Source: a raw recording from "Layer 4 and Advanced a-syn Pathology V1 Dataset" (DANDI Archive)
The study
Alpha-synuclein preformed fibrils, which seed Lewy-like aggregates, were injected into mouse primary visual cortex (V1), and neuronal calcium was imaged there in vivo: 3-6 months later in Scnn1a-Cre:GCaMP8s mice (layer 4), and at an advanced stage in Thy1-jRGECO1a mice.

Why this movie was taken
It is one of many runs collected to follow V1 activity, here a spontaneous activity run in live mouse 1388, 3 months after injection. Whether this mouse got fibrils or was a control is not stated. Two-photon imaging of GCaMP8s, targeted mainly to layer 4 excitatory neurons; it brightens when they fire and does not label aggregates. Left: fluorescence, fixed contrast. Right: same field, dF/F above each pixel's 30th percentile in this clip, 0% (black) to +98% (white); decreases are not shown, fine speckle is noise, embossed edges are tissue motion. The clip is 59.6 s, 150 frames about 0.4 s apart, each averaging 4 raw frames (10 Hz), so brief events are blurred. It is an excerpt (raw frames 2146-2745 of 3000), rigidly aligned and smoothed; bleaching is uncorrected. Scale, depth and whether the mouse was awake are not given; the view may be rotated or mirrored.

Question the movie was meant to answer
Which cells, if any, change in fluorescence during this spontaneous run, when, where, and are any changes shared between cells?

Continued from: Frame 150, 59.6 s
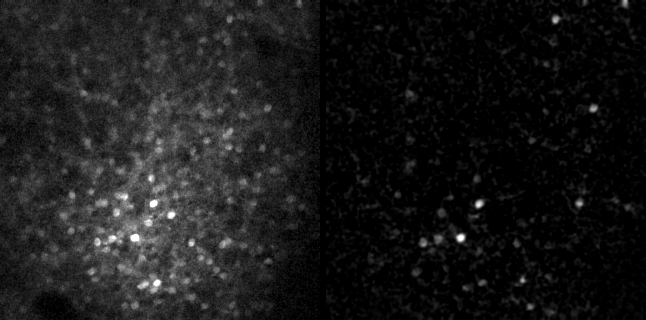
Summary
Layer 4 excitatory neurons receive thalamic and local input. When one spikes, calcium entry brightens GCaMP8s, and clearance then dims it. Over 59.6 s, a small, changing set of cells fired strongly while most of the layer stayed quiet. Two cluster neurons were elevated at 0.0 s; both faded to near baseline by about 13 s, and the central one fired again at 25.6 s. Other cluster cells led at 15–19 s, then a low group at 22–28 s. Recruitment widened at 28–36 s, with nearly coincident rises at 32.8 s. The far-right cell led at 38.4 s and fired again from 44.8 s. Two cluster neurons burst together by 43.2 s, and a third joined by 44.0 s and fired again near 50, 52 and 59 s. A low-cluster cell dominated at 46.8–49.6 s, and the neuron below the upper cluster cell at 54–57.6 s.

Beneath these bursts, somata and the signal between them rose and fell together across the field. The widest recruitment came at 45–47.6 s, when about 40–50 of some 300 visible somata were elevated; deep lulls came at 13.2 s and 58.0 s.

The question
Largely answered for which cells and when, and partly for sharing. Individual somata clearly change: the pair at 0.0 s, the far-right cell at 38.4 s and 44.8 s, several cluster cells at 44 s, and cluster plus distant cells at 59.6 s. Their strong bursts are mostly staggered.

Some change is shared. Among the half of the somata that were active, the mean pairwise correlation above local background was about 0.04, small but some eight times the upper limit of time-shuffled traces. It was similar at all distances and unchanged when lateral motion was accounted for. Most of it followed the field-wide signal. At 47.2 s about 50 somata were elevated together, more than shuffling gave. That fits a weak common drive more than local clusters, but the source is not shown, and depth changes or incomplete removal of neuropil signal could inflate it. Whether any particular pair, such as the two at 43.2 s, shares an input stays unresolved, with few events each and 0.4 s frames. Treatment is unstated and aggregates are unlabelled, so nothing here bears on synuclein effects.

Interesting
1. The field-wide signal fell by roughly 10% within about a second at 13.2 s and 58.0 s, with the tissue nearly still at the onsets, and the elevated somata fell with it. Neuropil calcium signals elsewhere are highly correlated with the local field potential [PMC9950142], so these may be changes in brain state. Depth shift remains possible. A calcium-insensitive co-label with pupil, locomotion and field potential recording would tell.

2. Several neurons fired again after long quiet periods, such as the central cell after more than ten seconds and the third cluster cell at least three times. Whether the same cells are recruited together each time could be tested by correlating motion-corrected traces over all 3000 frames against time-shuffled data.

3. Some neurons stayed elevated for seconds, such as the central cell early on and the cell leading at 54–57.6 s. The elevation is clear; repeated spiking is the probable cause, with slow calcium clearance less likely but possible. Cell-attached recording during imaging could separate them.

